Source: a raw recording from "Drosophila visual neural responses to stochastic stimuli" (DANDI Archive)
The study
The authors alter ion channel expression in single cell types of the fly motion-detection circuit and ask how the timing of these inputs sets speed tuning. T4 (light edges) and T5 (dark edges) are its direction-selective cells.

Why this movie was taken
It is one of many recordings, not chosen for what it shows, and may be uneventful. By its label it is a genetic control: slo (potassium channel slowpoke) RNAi transgene with no target cell type, female. T4 and T5 express GCaMP6f (brighter when calcium rises); two-photon imaging of the optic lobe in a living fly. Left: fluorescence, fixed contrast. Right: dF/F against each pixel's 25th percentile in this clip, -100% (black) to +556.8% (white), dim pixels damped. The clip covers 0 to 59.69 s (195 frames, 4 raw frames averaged in each), the start of a longer recording; times assume 13 Hz. Scale and orientation are not recorded. Visual stimuli were used, but what was shown here is not stored. Frames appear already motion-corrected, and 143 raw frames were moved back, so black margins and jumps are artefacts; horizontal stripes or uniform flicker are probably stray stimulus light.

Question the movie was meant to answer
Do calcium signals in T4 and T5 change during the session in this control, and where and when?

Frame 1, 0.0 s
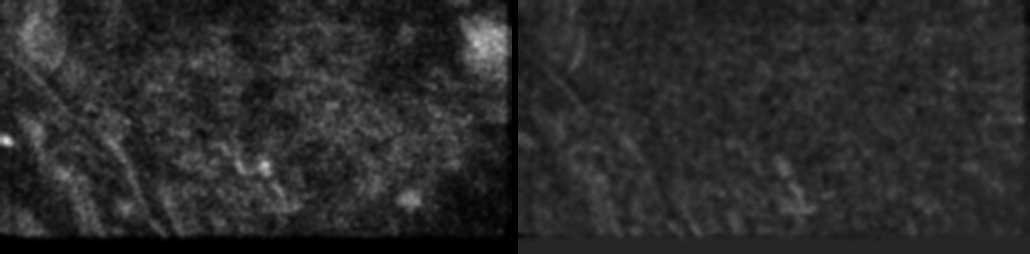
T4 and T5 are the fly's first direction-selective neurons: T4 dendrites in the medulla compare neighbouring points for moving light edges, T5 dendrites in the lobula do so for dark edges, and both send axons to the lobula plate, where four layers each prefer one direction of motion. Motion in a cell's preferred direction depolarises it, calcium enters, and GCaMP6f brightens. Slowpoke, a calcium- and voltage-gated potassium channel, helps repolarise neurons. Here its RNAi transgene has no driver to direct it to a target cell type, so channel levels should be normal and the recording gives a reference for responses when input timing is not altered.

At the start, most of the labelled tissue sits near its resting calcium level. A broad, faint mesh of GCaMP6f is probably neuropil packed with fine T4/T5 arbors, possibly lobula plate. Long thin fibres run along one flank and may be neurite bundles, while the rounded bright bodies at the margins could be somata or large swellings. A kinked, beaded process within the mesh is brighter than its neighbours and modestly above its own baseline, so it may hold slightly raised calcium. The flanking fibres are also faintly elevated along their edges, which a small tissue shift could equally produce. No widespread response is present yet.

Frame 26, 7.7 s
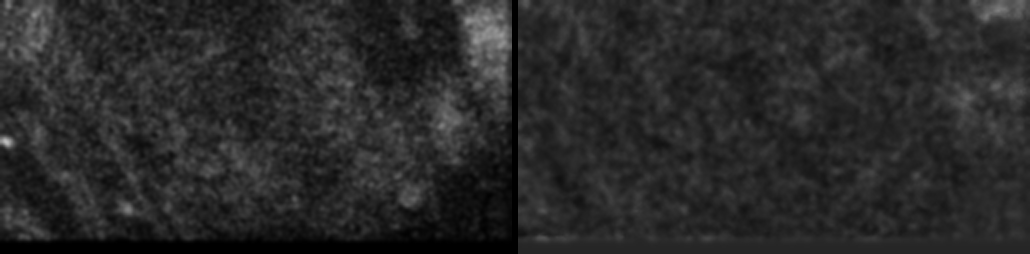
The T4/T5 arbors show no clear calcium response over these 7.7 s; most of what changes is probably which neurites lie in the imaging plane. Around 1.2 s the kinked process, the flanking fibres and a set of parallel fibres not resolved at the start all sharpen together, and dF/F rises modestly and broadly. By 7.7 s the kinked process has merged into a diffuse mesh and the flanking fibres have faded. Unrelated structures gaining and losing detail together suggests the brain moving in depth, though a small, brief calcium rise near 1.2 s cannot be excluded.

This weakens the earlier reading of raised calcium in the kinked process. A patch of neuropil near the large bright body at the margin ends slightly above its baseline, which could be local T4/T5 activity or brighter tissue drifting into view. Without a large, place-specific rise, nothing here points to a strong preferred-direction response.

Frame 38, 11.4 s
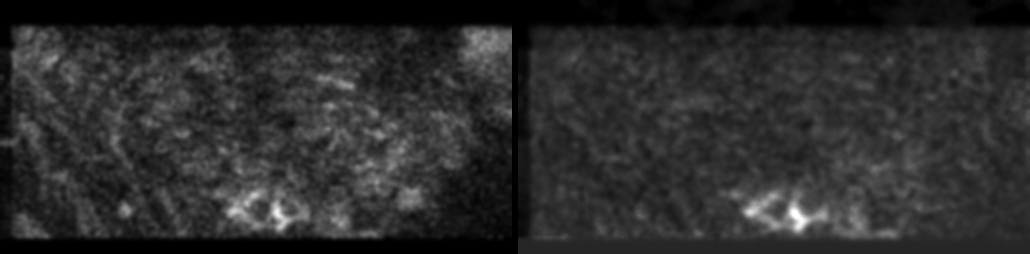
A compact cluster of T4/T5 processes probably takes up calcium at the end of this interval, the first strong, place-specific rise in the recording. A short streak on the lower neuropil border rises first, at 11.1 s. By 11.4 s a branching mesh surrounding dark gaps, a little nearer the flanking fibres and at baseline until then, far exceeds it, while a neighbouring patch rises weakly. The labelled neurites may be wrapping unlabelled profiles. GCaMP6f can brighten this fast when voltage-gated channels open, and confinement to one cluster would suit a stimulus crossing a small part of the retinotopic map, though the stimulus is unknown.

The recorded field is also displaced at 11.4 s. After realignment the nearby round body and flanking fibres hold their places, and the quiet neuropil keeps the texture it had before, so a large change of plane is unlikely. This favours calcium without proving it; persistence or decay would help decide.

Before this, fibres only sharpened and blurred. The patch beside the large marginal body lost its slight elevation, so it was not a sustained response.

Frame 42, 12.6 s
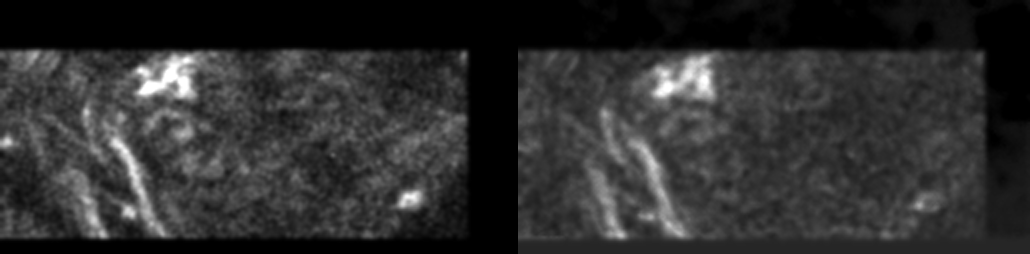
Calcium activity travels through the T4/T5 array, passing from one group of neurites to the next. The cluster that rose near the lower neuropil margin is joined at 11.7 s by a neighbour closer to the flanking fibres. By 12.0 s two compact groups are far above baseline, and by 12.6 s the strongest rise is at the opposite margin, with earlier sites largely dimmed. The rounded bodies hold their places throughout, which strengthens the calcium reading over the tissue-shift explanation for 11.4 s, although a depth change may still add to it.

The flanking fibres join in sequence: one pair rises by 12.0 s, then more distant fibres by 12.3 to 12.6 s. They are probably neurites of successively recruited columns. Because T4 and T5 map visual space, an edge crossing the fly's view could produce this sweep, but stimulus, direction and cell type are unknown. Dimming within about half a second suits brief excitation, as calcium is cleared and GCaMP6f releases it.

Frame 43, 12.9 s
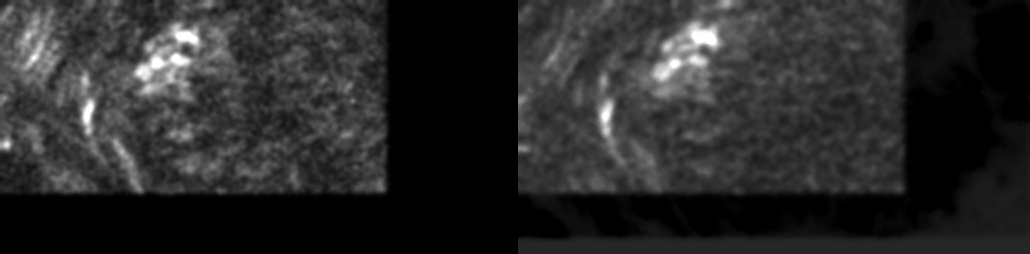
The sweep of calcium activity through the T4/T5 array continues, with the active front probably moving farther from where it began. At the opposite margin, the side of the cluster nearest the earlier sites dims to a faint mesh, while a row of bead-like processes and a compact group beyond it stand far above baseline. The beads could be presynaptic swellings or clipped branches. That farther group lay outside the imaged field at 12.6 s, so its onset cannot be timed; the earlier note's "strongest rise" there was judged from a cropped view.

The flanking fibres hand over too: the thick fibre active at 12.6 s fades, and one short stretch of its outer neighbour brightens strongly. Successive recruitment of neighbouring columns would explain this, fitting an edge crossing the retinotopic map. The recorded field is displaced differently in this frame, cutting off the lower neuropil, but after realignment the quiet middle neuropil has the texture seen in nearby frames, so a large depth change is unlikely. A small one could still sharpen one stretch of neurite while losing another. The opposing changes favour calcium over uniform flicker.

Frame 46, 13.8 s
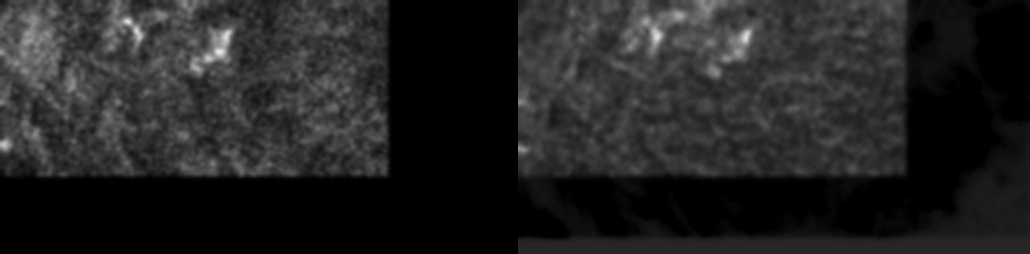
T4/T5 calcium activity is handed to new neurites once more and then wanes. The beaded cluster collapses within about 0.3 s to a faint mesh with one bright bead, while a patch at the field's edge peaks at 13.2 s and fades. Two small groups are brightest at 13.5 s, one closer to the flanking fibres and one on the far side of the old cluster, and both are dimmer but still raised at 13.8 s. Recruitment on both sides makes the earlier picture of a front moving one way too simple; a broad or oblique edge crossing several columns could activate separate groups, as could a change in depth.

The strongly active flanking fibre dims by 13.2 s and is nearly lost by 13.5 s, probably through calcium clearance and GCaMP6f unbinding. The round body on the fibre side is correctly realigned in each frame, so the handover is not a leftover sideways offset, but thin fibres that sharpen only at 13.5 s suggest depth still changes. The neuropil remaining in view is mostly near baseline; its lower part and the large marginal body are cut off.

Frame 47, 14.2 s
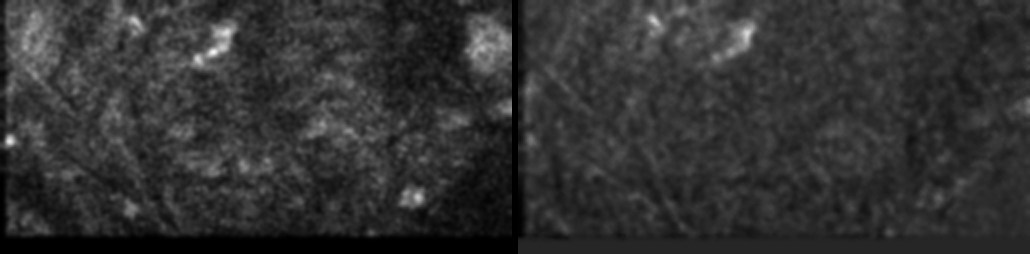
T4/T5 activity narrows to a few neurites as the sweep wanes, and the two remaining groups now decay differently. The group nearer the flanking fibres shrinks from a hooked, branching profile to a small bead, and the mesh beside it fades. The farther group stays well above baseline and nearly as bright as at 13.8 s. Both were raised at 13.5 s, so the farther one may still be receiving excitation or may have started with a larger calcium load that takes longer to clear; a small depth change could also hold it in focus.

The neuropil and large marginal body cut off at 13.8 s are back in view, mostly near baseline, so no strong response is present there now, though a brief one could have been missed. The flanking fibres regain faint outlines without a strong rise, probably through refocusing.

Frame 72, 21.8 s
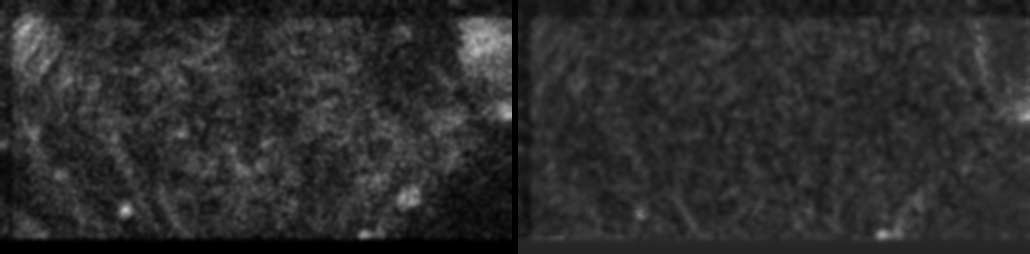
The T4/T5 array returns to rest: the last active group loses most of its calcium signal between 14.2 and 15.4 s and is indistinguishable from the surrounding neuropil by 16.6 s, while the smaller bead nearer the flanking fibres also disappears. This suits the end of excitation, with pumps and exchangers clearing calcium and GCaMP6f unbinding it, and it shows that the group's slower decay was not the start of a sustained response. No comparable sweep is seen through 21.8 s, though a brief one could fall between the sampled moments.

At 20.6 s a faint profile with a similar hooked shape reappears near the same place, then is lost by 21.8 s. It could be a weak re-excitation of the same neurites or their return to the imaging plane. The remaining rises lie along the edge of the large marginal body, at its small neighbour and at the neuropil border, where slight displacement or refocusing is likelier than calcium entry.

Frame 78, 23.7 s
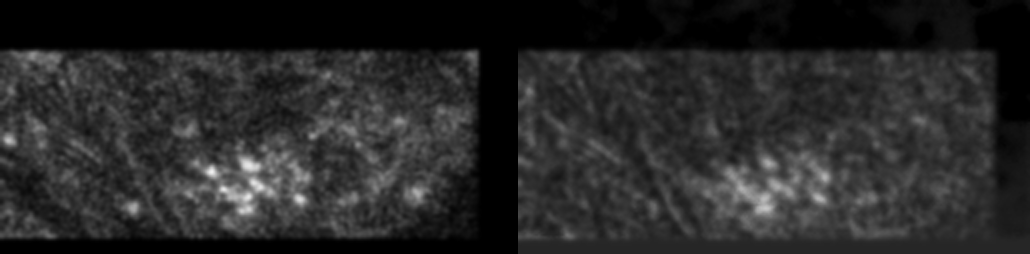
A second compact group of T4/T5 neurites probably takes up calcium at the end of this interval, about 12 s after the first. The array stays near rest through 22.8 s. Faint curved streaks along the lower neuropil border rise at 23.4 s, where a streak also preceded the first sweep, and are mostly lost by 23.7 s, when a patch of closely spaced beads in the lower neuropil, beside the flanking fibres, stands well above its baseline. The beads may be neighbouring terminals or branches driven together, as when an edge reaches their part of the retinotopic map; the stimulus and cell type remain unknown. The patch overlaps the area active at 11.7 s, so the same part of the map is probably driven again.

The recorded field is displaced at 23.4 and 23.7 s, as at 11.7 s. The small round bodies keep their places after realignment without matching the rise, and the quiet neuropil keeps its usual texture, which favours calcium over brighter tissue entering the plane. The thin parallel fibres appearing on the flank could still reflect a slight refocus, and so could the border streaks. Spread to neighbours or rapid decay would strengthen the calcium reading.

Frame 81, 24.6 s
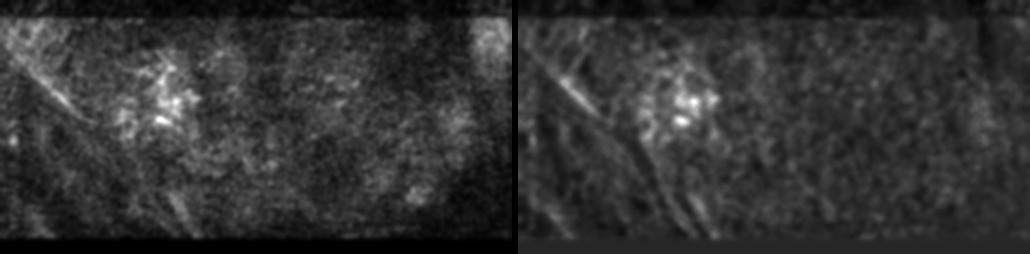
The second episode of T4/T5 calcium activity now travels, handing over from neurite to neurite much as the first did. The beaded patch beside the lower margin gives way by 24.0 s to two strong, elongated swellings on its inner side. These dim by 24.3 s as new profiles rise nearer the flanking fibres, and by 24.6 s activity is concentrated in a compact group toward the opposite margin, with the original patch nearly at baseline. This spread and decay supports calcium over tissue shift for the 23.7 s onset. Small bodies at both ends of the field keep their alignment, though one beside the fibres is lost at 24.6 s, so depth still contributes.

The flanking fibres brighten in turn: an upper pair and a short lower stretch by 24.0 s, then mainly the lower stretch, then another upper stretch as the lower one fades. They are probably neurites of successively recruited columns. A similar route about 12 s after the first sweep suggests a repeated moving stimulus crossing the retinotopic map, but the stimulus is unknown.

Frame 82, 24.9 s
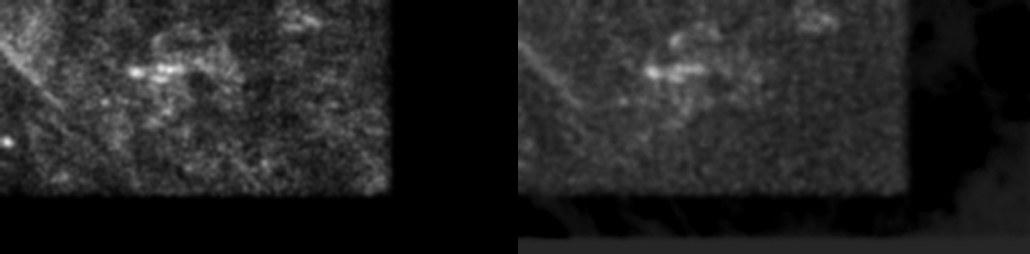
T4/T5 calcium activity passes to new neurites again and is probably beginning to wane. The compact group active at 24.6 s gives way within about 0.3 s to a short row of bright beads beneath a fainter, hooked branching mesh, less intense than the group before it. The recorded field is displaced in this frame, but after realignment the left-over landmarks and the texture of the quiet neuropil agree with later, undisplaced frames, so the change is unlikely to be only another depth. Some beads may still belong to the same neurites.

The upper flanking fibre drops from strongly raised to only slightly above baseline, consistent with calcium clearing. A second, weaker group is raised farther toward the opposite margin, but it lay at the edge of the previous field, so its onset cannot be timed. This pairing of a hooked group and a farther one resembles the end of the first sweep, supporting a repeated stimulus. The lower neuropil and large marginal body are out of view and cannot be judged.

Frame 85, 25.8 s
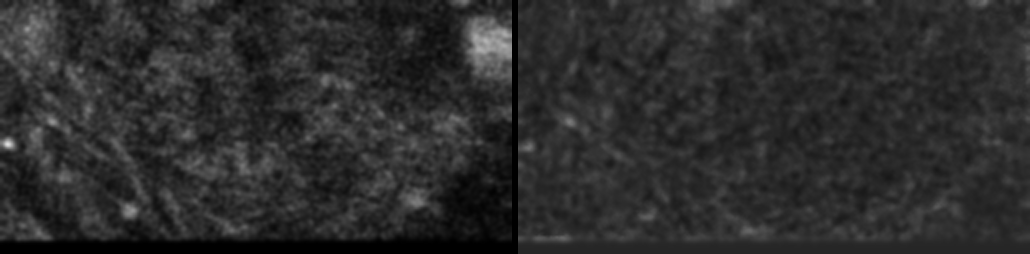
The second episode of T4/T5 calcium activity ends, and the array is nearly back to rest about 2 s after it began. The bead row loses its signal by 25.2 s, as does the weaker group beyond it, while a diffuse patch at the field's edge is raised. That patch fades at 25.5 s and is almost at baseline by 25.8 s. It may be a last group of neurites being excited, but it is only modest in raw fluorescence and borders the cropped margin, where an artificially low baseline could exaggerate dF/F.

The upper flanking fibre has faded by 25.2 s as a short stretch near the small bright body rises, then declines through 25.8 s. This resembles the earlier handovers between neighbouring neurites, although refocusing could contribute. Rapid loss at several sites fits falling excitation and calcium clearance. The lower neuropil and large marginal body, back in view from 25.5 s, stay near baseline, so the episode has left no sustained response there.

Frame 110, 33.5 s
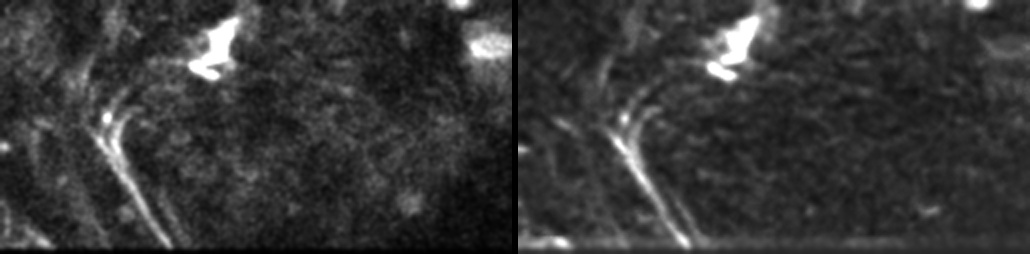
A third group of T4/T5 neurites probably takes up calcium after about 7 s of rest. Through 32.6 s the array stays near baseline, with flanking fibres only sharpening and blurring. At 32.9 s a small group rises at the margin opposite the earlier starting sites, and by 33.2 to 33.5 s it is a compact, branched profile far above baseline. Several flanking fibres rise with it, and their curved ends bend toward the active group; a faint strand between them suggests, without proving, that they supply it.

The lower neuropil and most of the mesh remain at rest, so the response is local, as if a stimulus occupied a small part of the retinotopic map. Both earlier sweeps ended near this margin, so this one begins where they finished. It starts about 9 s after the second, which does not match a strict 12 s repeat.

The recorded field was displaced in several frames between 28.0 and 31.1 s without any group brightening, so displacement alone does not produce such a signal. The landmarks drift only slightly at 33 s; that brings a bright spot beside the large marginal body into view and may sharpen the fibres, but it cannot readily explain the group.

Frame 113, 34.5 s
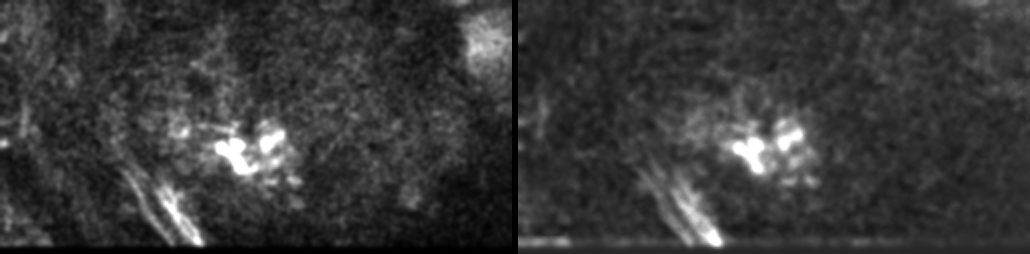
A third sweep of calcium activity crosses the T4/T5 array, running from the far margin toward the lower neuropil, opposite to the general course of the first two. The branched group dims from 33.8 s as a neighbour just below it rises. By 34.2 s both are weaker and faint beads appear farther down; by 34.5 s a beaded cluster at that site is far above baseline, while the starting group is nearly at rest.

The flanking fibres hand over too: the curved pair fades while inner neighbours rise, supporting the idea that each fibre serves a different active group. A stimulus moving the opposite way would explain this, probably exciting T4/T5 subtypes tuned to that direction, whose axons occupy another lobula plate layer. The frames cannot show whether these are different cells from before. The bright spot beside the large marginal body is lost again as the tissue drifts slightly back, but the stepwise rise and fall favours calcium.

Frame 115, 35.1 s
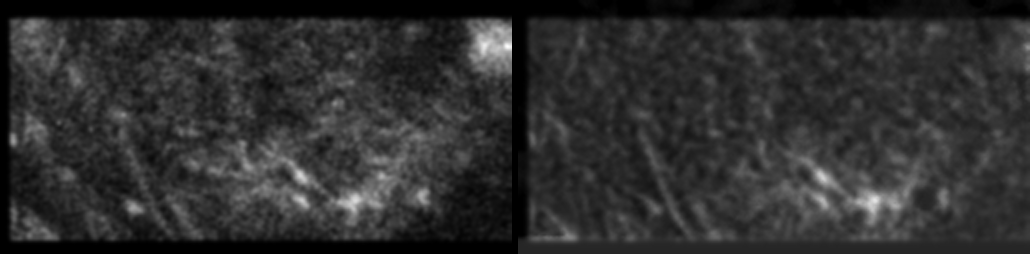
The third sweep of T4/T5 calcium activity reaches the lower neuropil margin and wanes. By 34.8 s the beaded cluster has dimmed to a mesh around dark gaps, while two elongated swellings and a short process beyond them, farther from the flanking fibres, stand far above baseline. At 35.1 s activity lies closest to the lower margin, smaller and dimmer but still well above baseline, and the cluster's former site is near rest. Excitation probably moved on to neighbouring columns and then fell, with each site fading within about 0.3 to 0.6 s. This continued advance supports a course opposite to the first two sweeps, as a reversed stimulus would produce, though the stimulus is unknown.

The inner flanking fibres lose most of their rise along with the cluster, which fits the idea that they serve it. No comparably strong fibre accompanies the last active group, so its supply may lie outside the plane. A small body near the margin leaves a dark spot beside a brighter rim in dF/F, showing that slight tissue displacement contributes to the weaker residual signals there.

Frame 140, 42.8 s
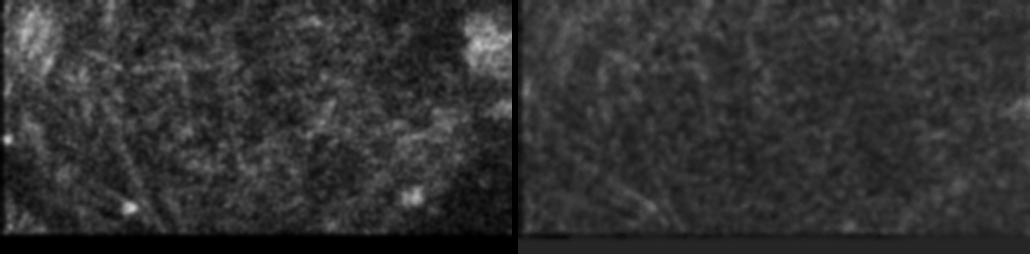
The third sweep ends and the T4/T5 array settles back to rest. The last active group, still well above baseline at 35.1 s, has all but gone by 35.4 s, leaving a weak patch by the lower border, and the inner flanking fibres keep only faint outlines, so falling excitation and calcium clearance have left no sustained response. At 36.3 s a weak streak lies along the lower neuropil border beside the small body, beyond the last active group, and is gone by 37.5 s. It could be a final, weakly driven set of neurites on the same course, but a slight shift of that border is at least as likely.

Through 42.8 s no further compact group becomes active; a coarse pattern across the whole field in dF/F at 37.2 s comes from slight misalignment, not calcium. This quiet resembles the gaps between earlier sweeps and suggests that T4/T5 need a particular stimulus to respond. The thin flanking fibres faintly raised at 42.8 s sharpen alongside the small bodies, which points to refocusing.

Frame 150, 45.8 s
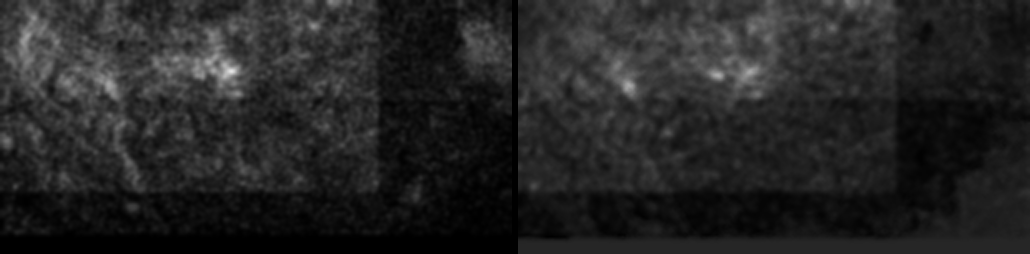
A fourth group of T4/T5 neurites probably takes up calcium, ending about 10 s of rest. Through 44.9 s the array stays near baseline, with only a faint bead in the neuropil and brief sharpening of the lower flanking fibres, which refocusing could explain. At 45.2 s a compact, branched group beside the fibres stands far above baseline, with a beaded strand raised along the upper neuropil beyond it. The branched group peaks at 45.5 s; by 45.8 s it is smaller and dimmer, while a broader cluster below the strand, farther into the neuropil, is raised, so activity has probably passed to neighbouring columns.

This starts about 12 s after the third sweep, as the second followed the first, suggesting stimuli repeated in pairs, though the stimulus is unknown. The strand begins near where the third sweep began, and the cluster lies on that sweep's path, so the course is probably the same, with an extra group beside the fibres.

The recorded field is displaced in some of the averaged frames, which leaves hard-edged dark side and lower bands; these are not falling calcium. Landmarks stay in place, so a large change of plane is unlikely.

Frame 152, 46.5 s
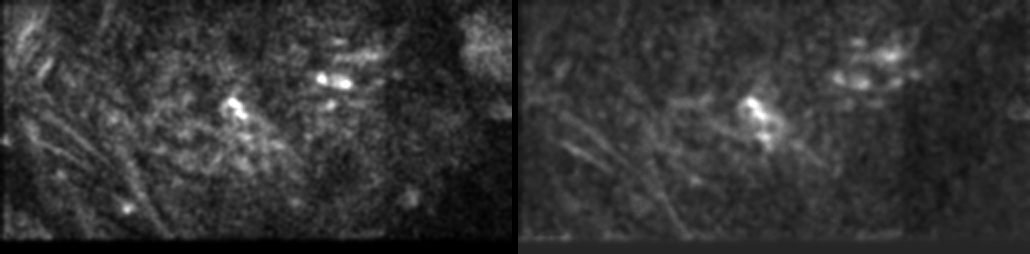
The fourth episode of T4/T5 activity spreads further from the flanking fibres, and two groups are now active at once. The group beside the fibres is back near rest by 46.2 s. The broad cluster has given way to a branching, hooked group lower in the neuropil, which is a compact set of bright beads at 46.5 s and so has not yet passed its excitation on. This group advances toward the lower neuropil along the path of the third sweep. A second set of beads and elongated processes, nearer the large marginal body, now also stands far above baseline; its inner part was only faint at 46.2 s, while the rest was out of view. It has no counterpart in the third sweep. A broad edge crossing the retinotopic map could excite both groups, though the stimulus is unknown.

The long flanking fibre and a short curved process raised at 46.2 s dim as an outer fibre becomes the brighter one, probably another handover between columns. Many fibres sharpen together, so depth changes too, but small bodies shift far less than the activity does, favouring calcium.

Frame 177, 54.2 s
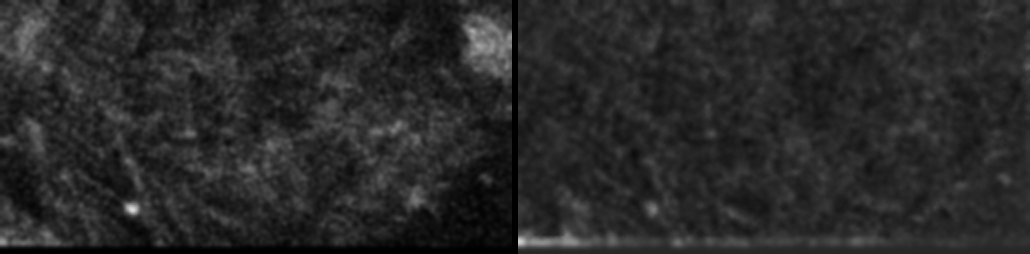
The fourth episode of T4/T5 calcium activity reaches the lower neuropil and then ends. At 46.8 s the hooked group has dimmed and a ring of beads just below it is raised, while the group nearer the large marginal body fades. By 47.1 s one bright bead remains there, and short processes rise along the lower neuropil border; most are dim by 47.4 s. The episode thus finishes near the same margin as the third sweep, about 2 s after it was first seen, which fits excitation passing between columns followed by calcium clearance.

By 47.7 s only a weak pair of beads nearer the large marginal body and a faint strand are left, and these are almost gone by 48.9 s. Around 48.3 to 48.9 s the small body at the lower neuropil margin and its neighbour brighten, then dim by 50.5 s. This could be local calcium, but refocusing is at least as likely. Short stretches of flanking fibre, with a spot near their upper end, brighten at about 51 s and soften by 52.9 s without any active group in the neuropil, which also suggests depth movement. The bright lower border is an edge artefact. The array otherwise rests through 54.2 s, so no sustained change follows the sweep.

